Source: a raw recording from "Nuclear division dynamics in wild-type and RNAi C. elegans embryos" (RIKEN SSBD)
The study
A collection of 3D time-lapse recordings of early C. elegans embryos, either wild type or with one gene silenced by RNAi, made to measure nuclear division dynamics.

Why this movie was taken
It is one of several wild-type (N2) recordings in the collection, with no gene silenced. Imaging is label-free DIC: there is no fluorescent marker, and contrast comes from optical gradients in the specimen, with shadow-like relief. The six panels are six focal planes of the same embryo, 3.5 µm apart, in reading order (top row left to right, then bottom row), so a nucleus can pass from one panel to the next. There are 180 frames, 40 s apart, from 0 to 119.3 min; time zero is the start of recording, and time since fertilisation is not recorded. Scale 0.158 µm per pixel. Anterior is not marked. Each frame was shrunk and divided by its median brightness, so overall brightness cannot be compared over time. Twenty frames are missing from this copy and appear black; these are not events. Changes between planes or faster than 40 s may be missed.

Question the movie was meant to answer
When and where do nuclei divide in an unperturbed early embryo, and how do their number, size and position change over time?

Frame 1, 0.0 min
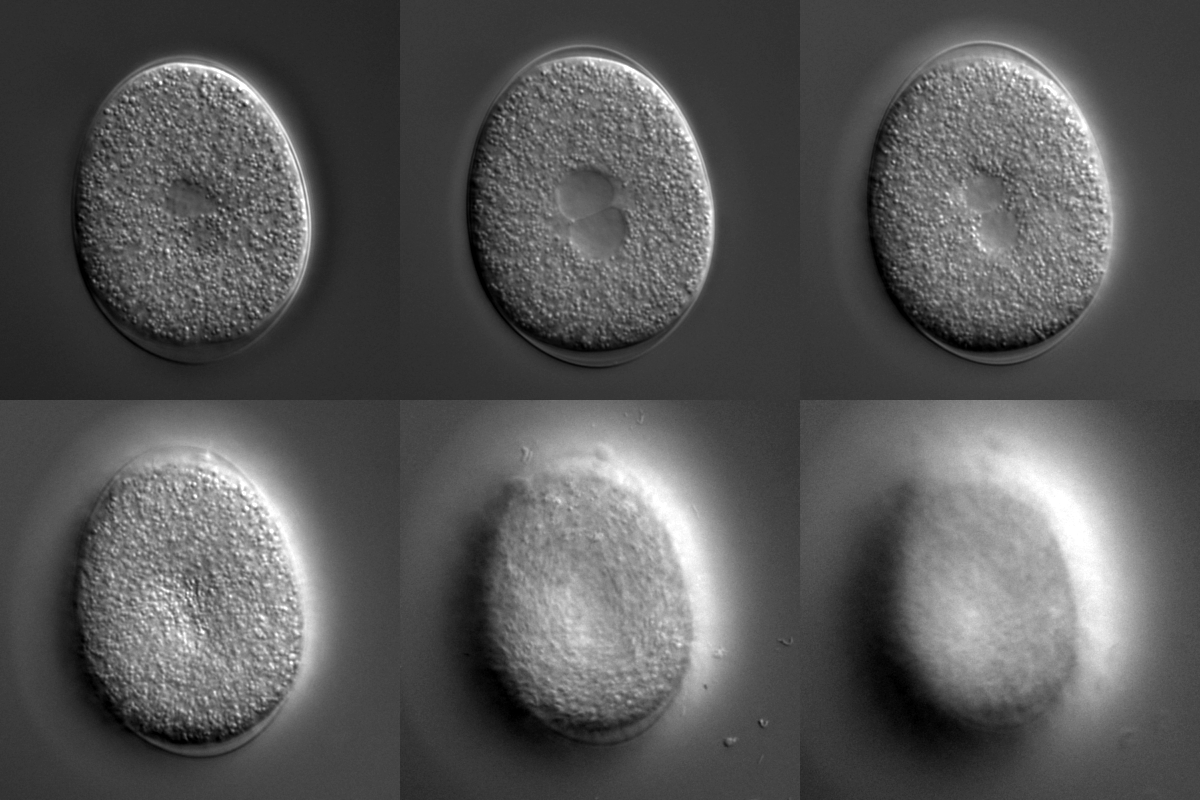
The C. elegans zygote has brought its two parental pronuclei together and is preparing for its first mitosis. It is still a single cell inside its eggshell: no cleavage furrow crosses it, and two smooth, rounded pronuclei press against each other near mid-cell. Contrast arises because yolk and lipid granules pack the cytoplasm but are excluded from nuclei, so the pronuclei show as clear discs, best in the second and third planes.

From other work, the oocyte and sperm pronuclei usually meet in the posterior half, drawn together by dynein and microtubules from the sperm-derived centrosomes. The pair then centres and rotates, placing the centrosomes on the long axis before the envelopes break down. PAR polarity then displaces the spindle posteriorly, so division gives a larger AB and a smaller P1 cell, which later divide at different times.

Here the pair is already nearly central, but one pronucleus lies ahead of the other along the long axis. Because centrosomes normally flank the junction between them, rotation is probably still incomplete, although the centrosomes are not resolved. The pronuclei cannot be assigned to egg or sperm, nor the poles to anterior or posterior. With no gene silenced, the recording will provide the normal timetable and positions of nuclear divisions.

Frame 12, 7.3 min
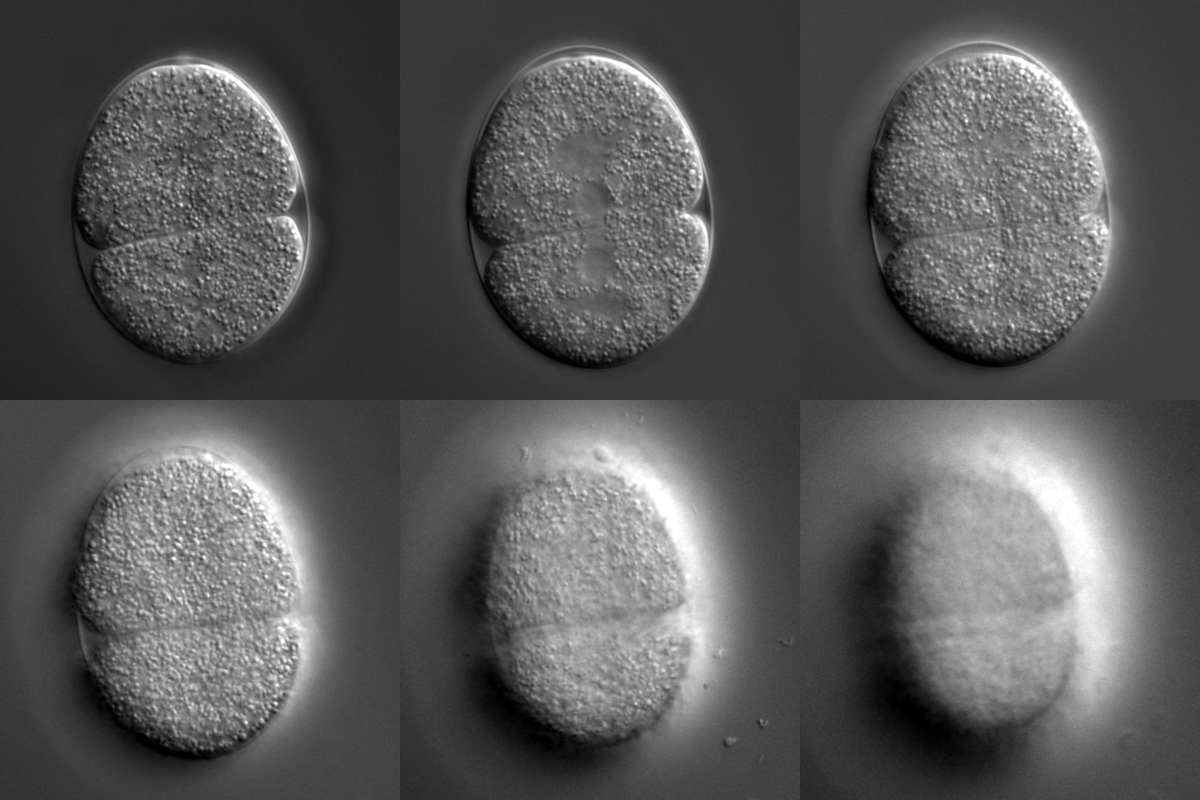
The zygote has completed its first mitosis and split unequally into two cells. By 1.3 min the smooth pronuclear outlines had become ragged and merged, so the envelopes were breaking down and the parental chromosomes could join one spindle. That spindle lay oblique at 2.7 min, and by 4.7 min it was elongated between two yolk-free asters and tilted the other way. This change of tilt fits the rocking known from cortical dynein pulling on astral microtubules, though the sampling is too sparse to prove it.

Now a membrane separates the cells, and each is rebuilding a small, clear nucleus near it, with a centrosomal clearing on the far side. The larger cell is probably AB and the smaller P1, which would put anterior at the larger cell's end. P1's flattened clearing, against AB's rounder one, supports this: stronger posterior pulling is known to flatten that centrosome. The midzone has presumably signalled through RhoA to position the actomyosin ring.

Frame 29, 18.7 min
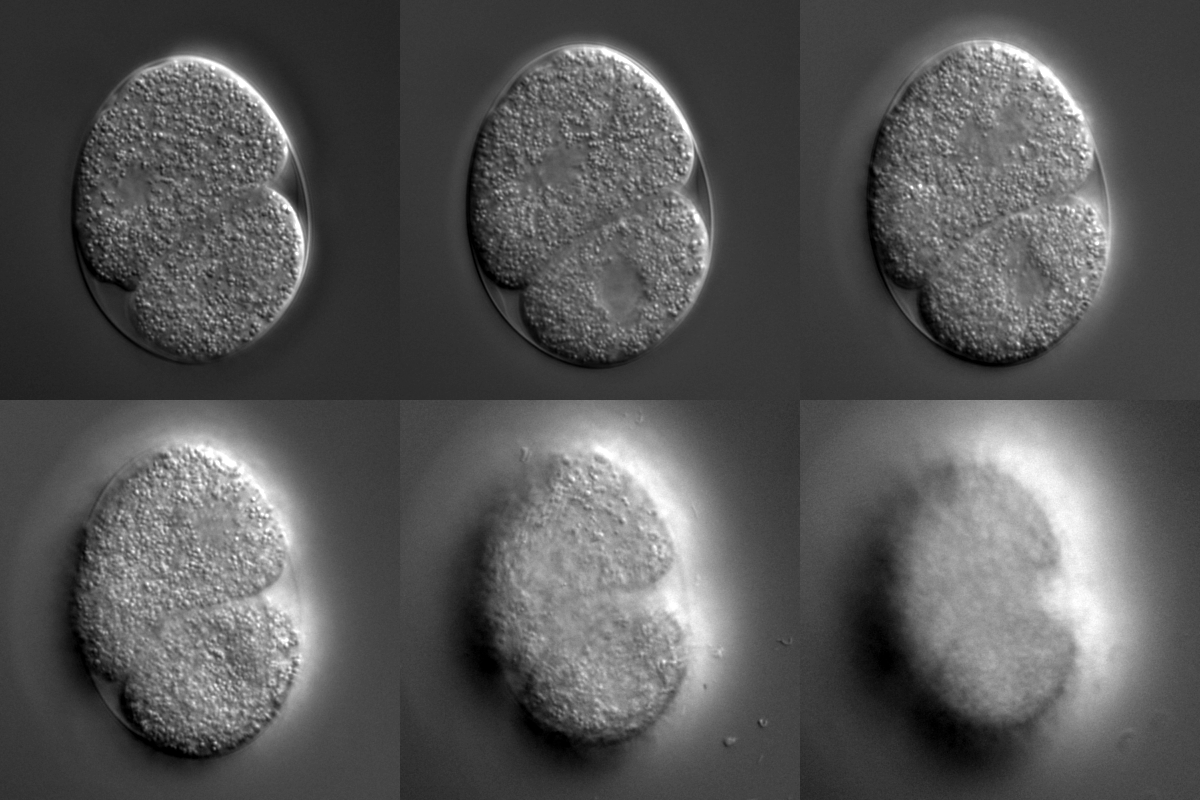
AB has entered mitosis ahead of P1, and the two cells' cycles are now visibly out of step. Both nuclei first swelled as they rebuilt, from small discs at 9.3 min to large ones by 14.7 min, consistent with nuclear import and DNA replication. By 16.7 min AB's nuclear outline was shrinking and blurring, suggesting envelope breakdown, while P1's stayed large and round.

AB now has two well-separated yolk-free poles, one in the shallower planes and the other on the opposite side and deeper, so its spindle is probably in anaphase, though no furrow yet splits the cell. P1 retains a single clearing, now narrower and less crisp, so it may be nearing envelope breakdown. This order strengthens the AB/P1 assignment; in other work, AB's lead reflects PAR-dependent enrichment of PLK-1 and CDC-25, and checkpoint delay in P1.

As AB elongates, one side pushes posteriorly past P1 and their boundary tilts; eggshell confinement probably skews the transverse spindle this way.

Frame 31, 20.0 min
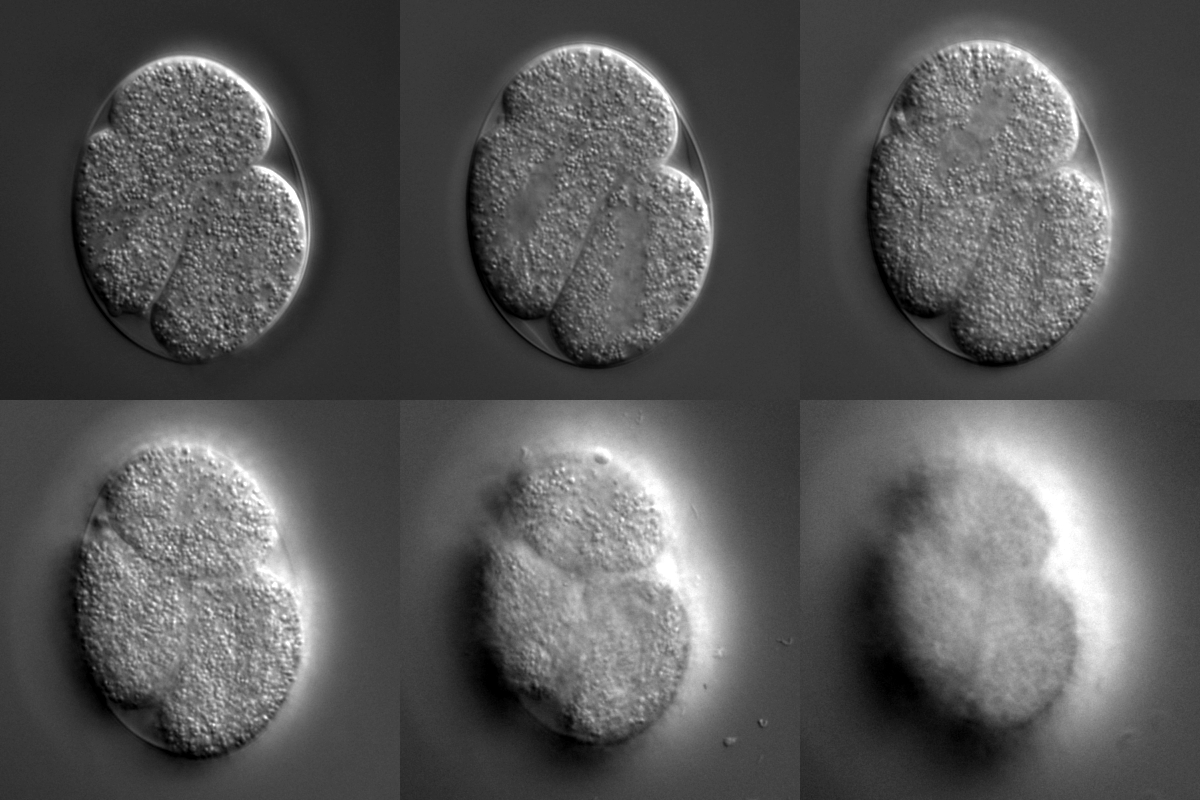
AB is now in cytokinesis while P1 has assembled its own spindle, so the embryo is passing from two cells toward four. A furrow notches AB's outer edge in the shallower planes, and in the deeper ones a boundary already separates the anterior daughter, probably ABa, from the other, probably ABp. The furrow is thus apparently closing unevenly, as in other early-embryo work, although its interior course in the middle planes is unclear. ABa has a small, clear disc beside a clearing farther from the division plane, suggesting that its nucleus is re-forming with its centrosome behind it.

ABp has slid farther along P1's flank, steepening their contact. That skew probably begins the diamond arrangement, in which ABp marks the dorsal side.

P1's rounded clearing stretched by 19.3 min and is now a long yolk-free band along its long axis. Its envelope has probably broken down, about two minutes after AB's, and this orientation would divide the P lineage along the anterior–posterior axis.

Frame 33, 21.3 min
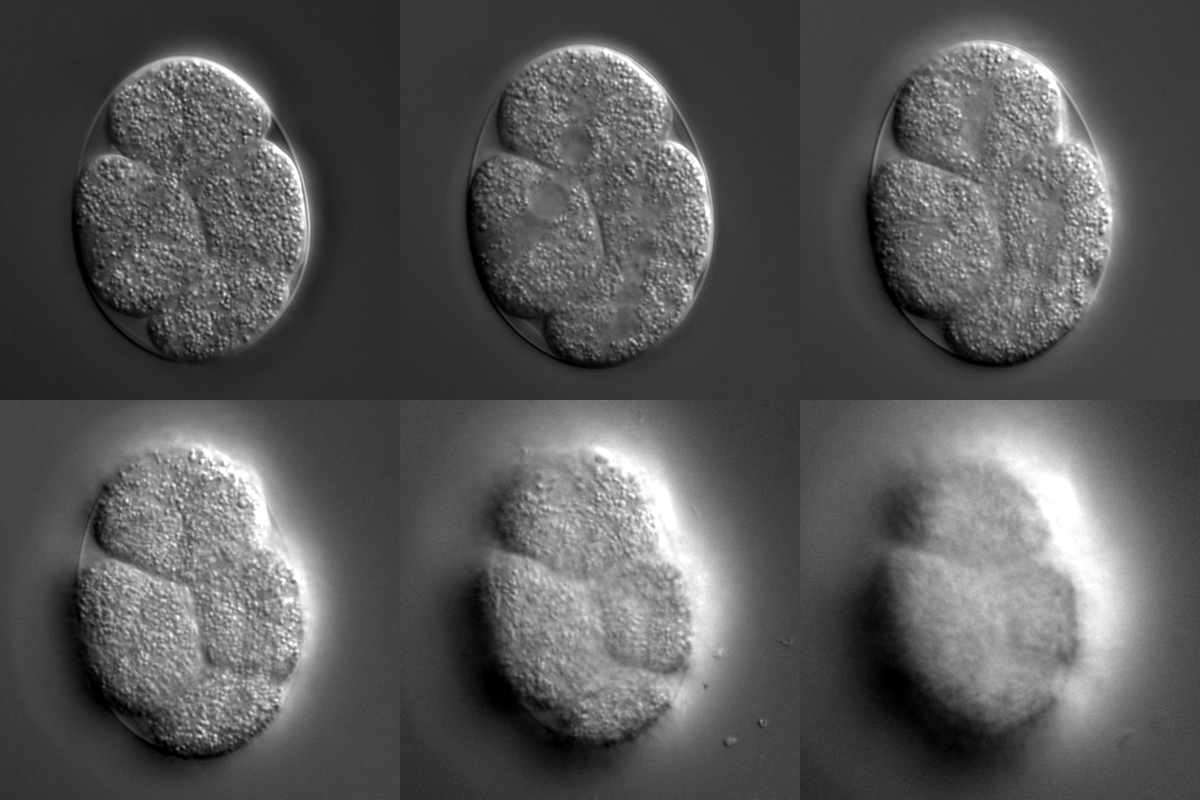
The embryo is becoming a four-cell embryo: AB has largely finished cytokinesis, and P1 is now cleaving into its probable daughters, EMS and P2. By 20.7 min the ABa–ABp boundary was clear through the middle planes. Both AB daughters now hold small, clear nuclei close to that boundary, ABp's the larger and rounder, consistent with envelopes resealing and importing protein around decondensing chromosomes.

P1's spindle was still one long band at 20.7 min. Forty seconds later it is two yolk-free clearings with a faint line between them, probably the separating chromosome sets. A sharp transverse boundary crosses the deeper planes but is faint or absent in the shallowest, so this furrow too probably closes unevenly.

ABa and P2 lie at opposite ends, with ABp and EMS on opposite flanks, giving the diamond and supporting the earlier axis assignments. ABp touches P2; in other work, this contact lets P2's APX-1 activate GLP-1/Notch in ABp, distinguishing it from ABa.

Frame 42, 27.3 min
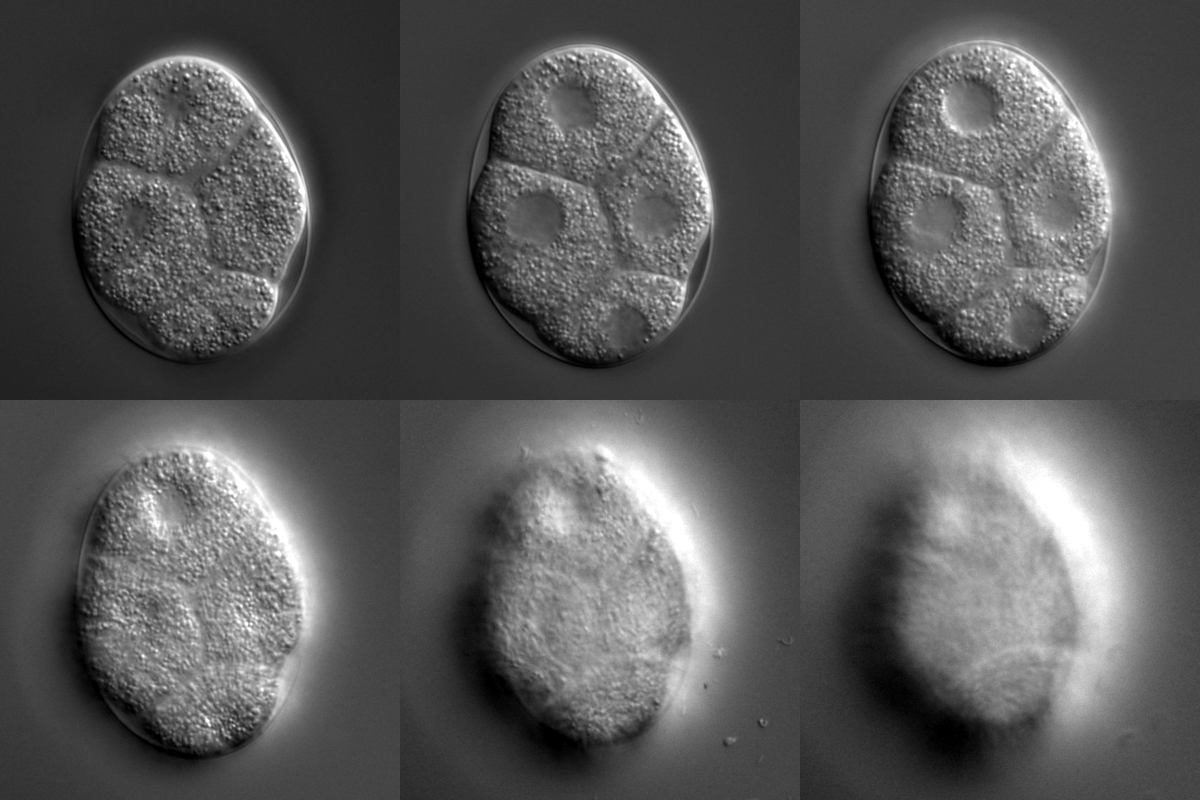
The embryo has finished dividing to four cells, and all four have entered interphase. By 22.7 min a sharp boundary reached the shallow planes between EMS and P2, completing the uneven cleavage seen earlier. Each cell now holds one round, yolk-free nucleus.

The nuclei regrow in the order their cells divided. ABa and ABp had distinct discs by 22.7–23.3 min, while those of EMS and P2 were smaller and fainter; by 27.3 min EMS's approaches theirs, but P2's is still smallest. Nuclear import probably drives this swelling, with P2's smaller cytoplasm limiting its nucleus. ABa's nucleus has also left the division plane for mid-cell, presumably moved by centrosomal microtubules.

The cells first rounded up, leaving gaps under the eggshell, then by 27.3 min flattened together as mitotic cortical tension presumably relaxed. EMS now shares a broad face with P2; in other work, P2's Wnt signal MOM-2 acts through this contact to polarise EMS for endoderm.

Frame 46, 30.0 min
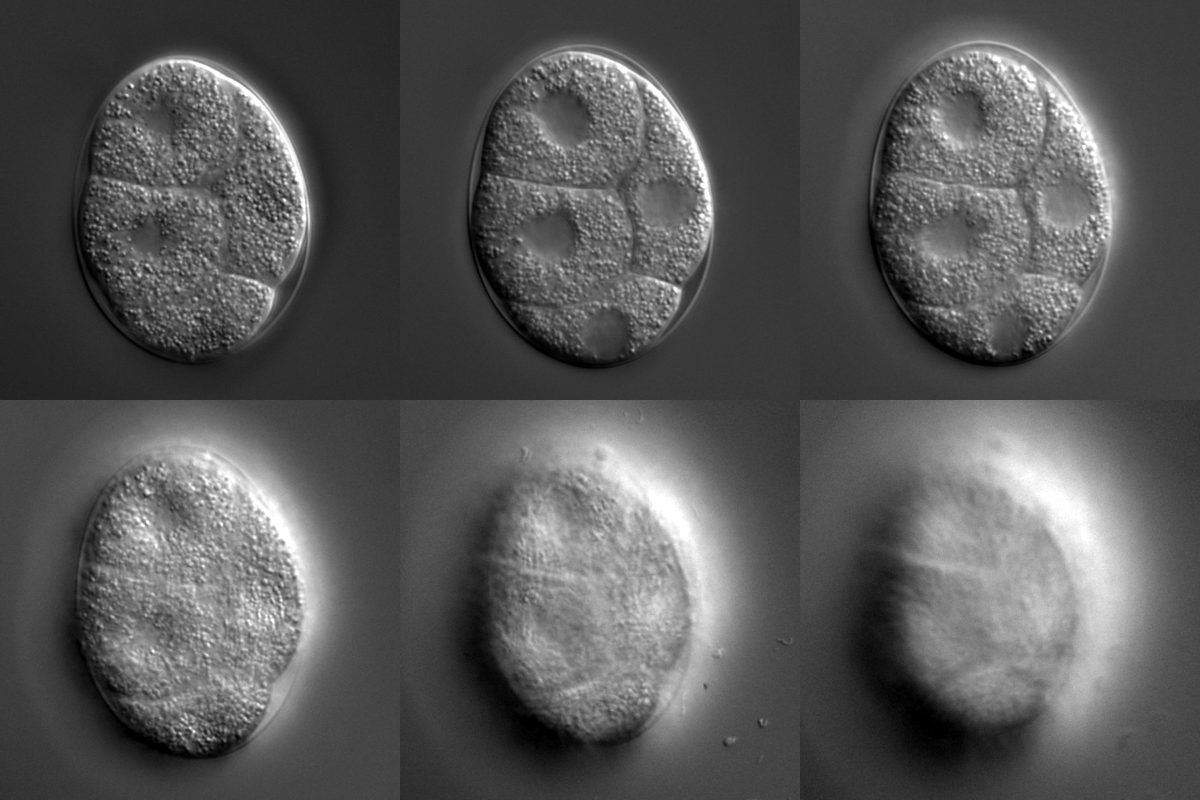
ABa and ABp are entering mitosis just as the four cells rearrange within the eggshell. Their nuclei are large and sharply bounded at 28.0–28.7 min, but by 30.0 min the edges are ragged and ABp's clear disc has begun to shrink, from about 8.6 to 7.7 µm across. Envelope breakdown is probably starting in both AB daughters together, while EMS and P2 keep crisp, intact nuclei and P2's remains smallest.

Meanwhile EMS extends anteriorly along the ABa flank: between 27.3 and 30.0 min their oblique boundary swings almost parallel to the long axis, while the ABa–ABp boundary becomes nearly transverse. From about 28.7 min that boundary also becomes clear in the deepest planes. Outer notches flatten and the P2 nucleus shifts toward the posterior midline, so P2 now caps that pole while still touching ABp and EMS, preserving both signalling contacts.

The shift is probably driven by cadherin-based adhesion and cortical tension, with the shell limiting where cells can spread. Some rotation of the whole embryo may contribute, but the changed angles between boundaries favour true rearrangement.

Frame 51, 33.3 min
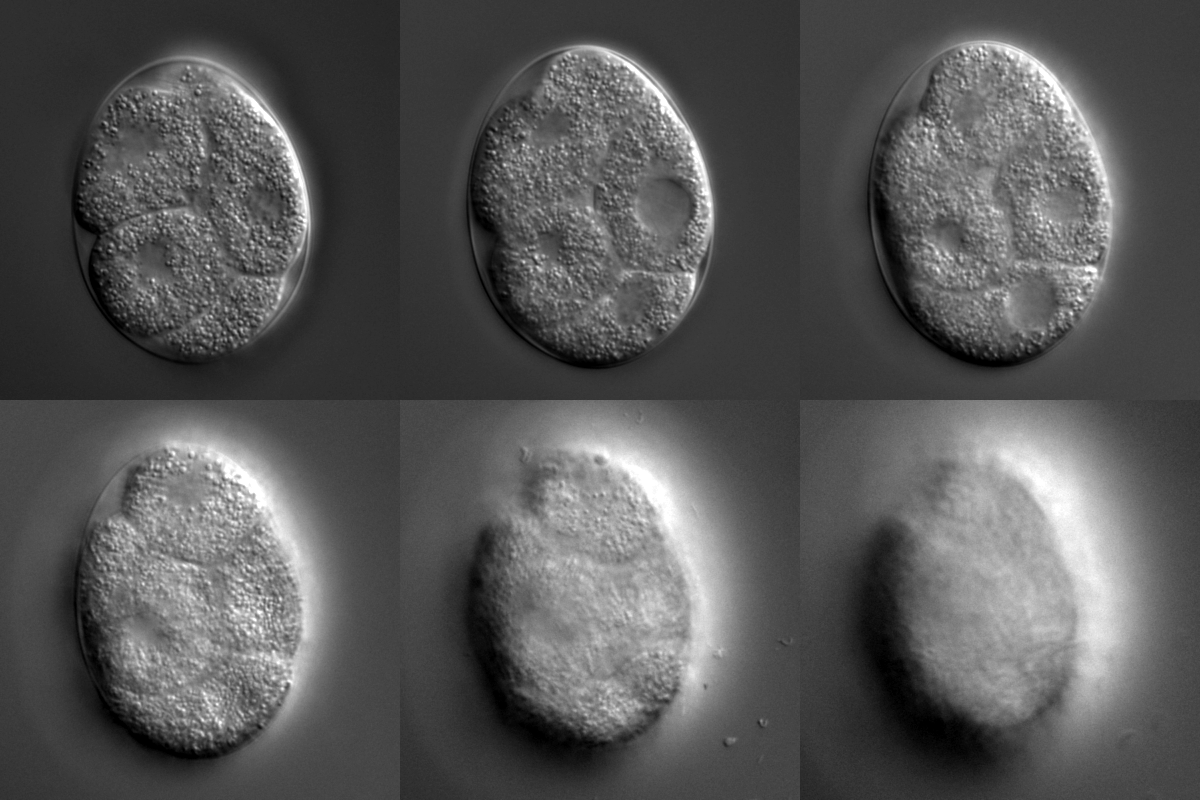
ABa and ABp have gone through mitosis nearly together and are now splitting, while EMS and P2 lag with intact, enlarging nuclei. The two AB clearings lost definition and shrank from 30.0 min, ABp's to about 4.8 µm across by 32.0 min, as expected when spindles replace nuclei. By 32.7 min the AB cells have drawn away from the shell at the anterior pole, and by 33.3 min a furrow notches ABa, between an anterior daughter in the deeper planes and another in the shallower ones.

Both spindles probably run through the depth, so each is seen nearly end-on as a small clearing. As the cells divide, the ABa–ABp boundary slides posteriorly in shallow planes and lies further anterior in deep ones. This matches the chiral skew known from other work, in which counter-rotating actomyosin flows in dividing ABa and ABp tilt them so that left daughters lie ahead of right ones (PMC4269833). With anterior and ventral placed as before, the shallow planes should show the right side and the deep ones the left, unless the image is mirrored. The deep daughters would then be ABal and ABpl, though ABp's furrow is not clearly resolved.

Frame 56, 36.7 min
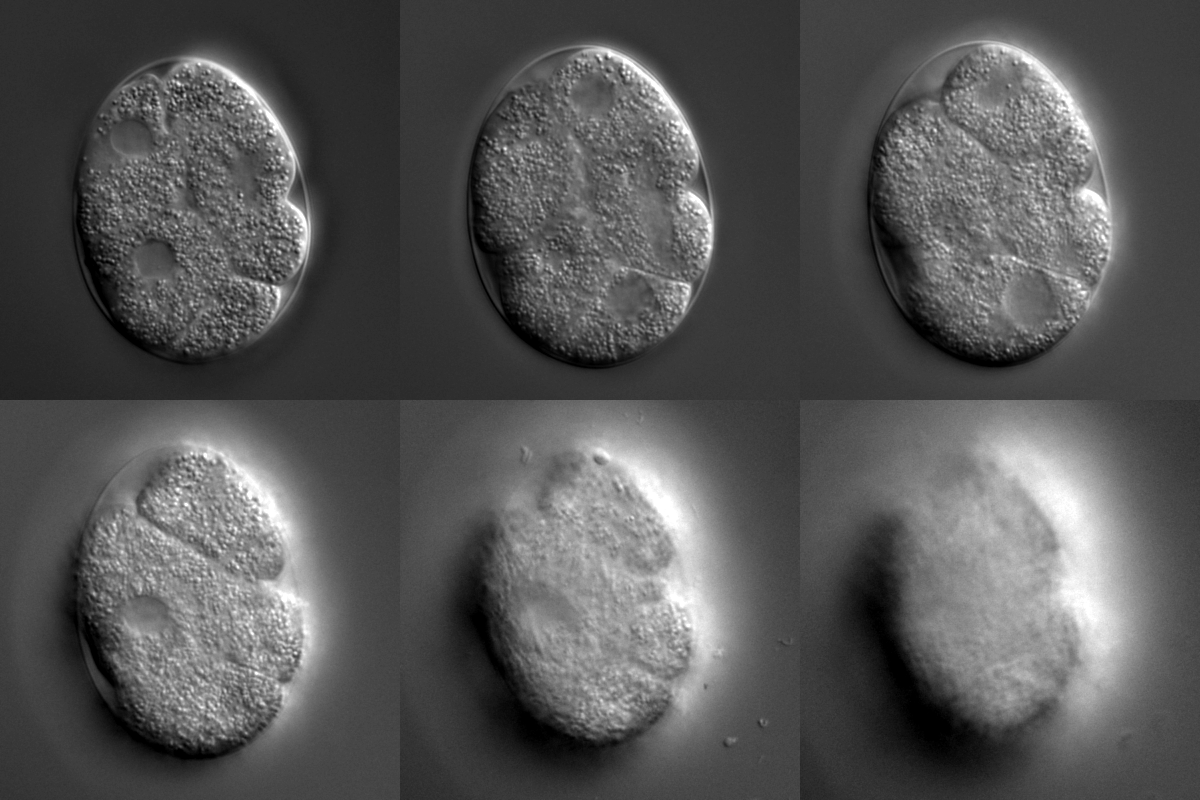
The four AB granddaughters have rebuilt their nuclei, and EMS is now cleaving while P2 still waits. By 36.7 min four discs mark the AB cells: two in the shallowest plane, one anterior in planes two and three, and one deeper in planes four and five. This resolves ABp's division, which was unclear before. Each deep nucleus lies ahead of its shallow sister, supporting the chiral skew and the ABal/ABpl assignment.

EMS's crisp nucleus blurred by 34.7 min and became a clearing elongated along the long axis by 35.3 min, so its envelope had probably broken down and a spindle formed. A furrow now notches its outer, ventral side, setting off probable E beside P2 from MS anteriorly. In other work, P2's Wnt and MES-1/SRC signals align this spindle and help specify E as endoderm.

P2 keeps a large, sharply bounded nucleus, extending the division order AB daughters, EMS, then P2.

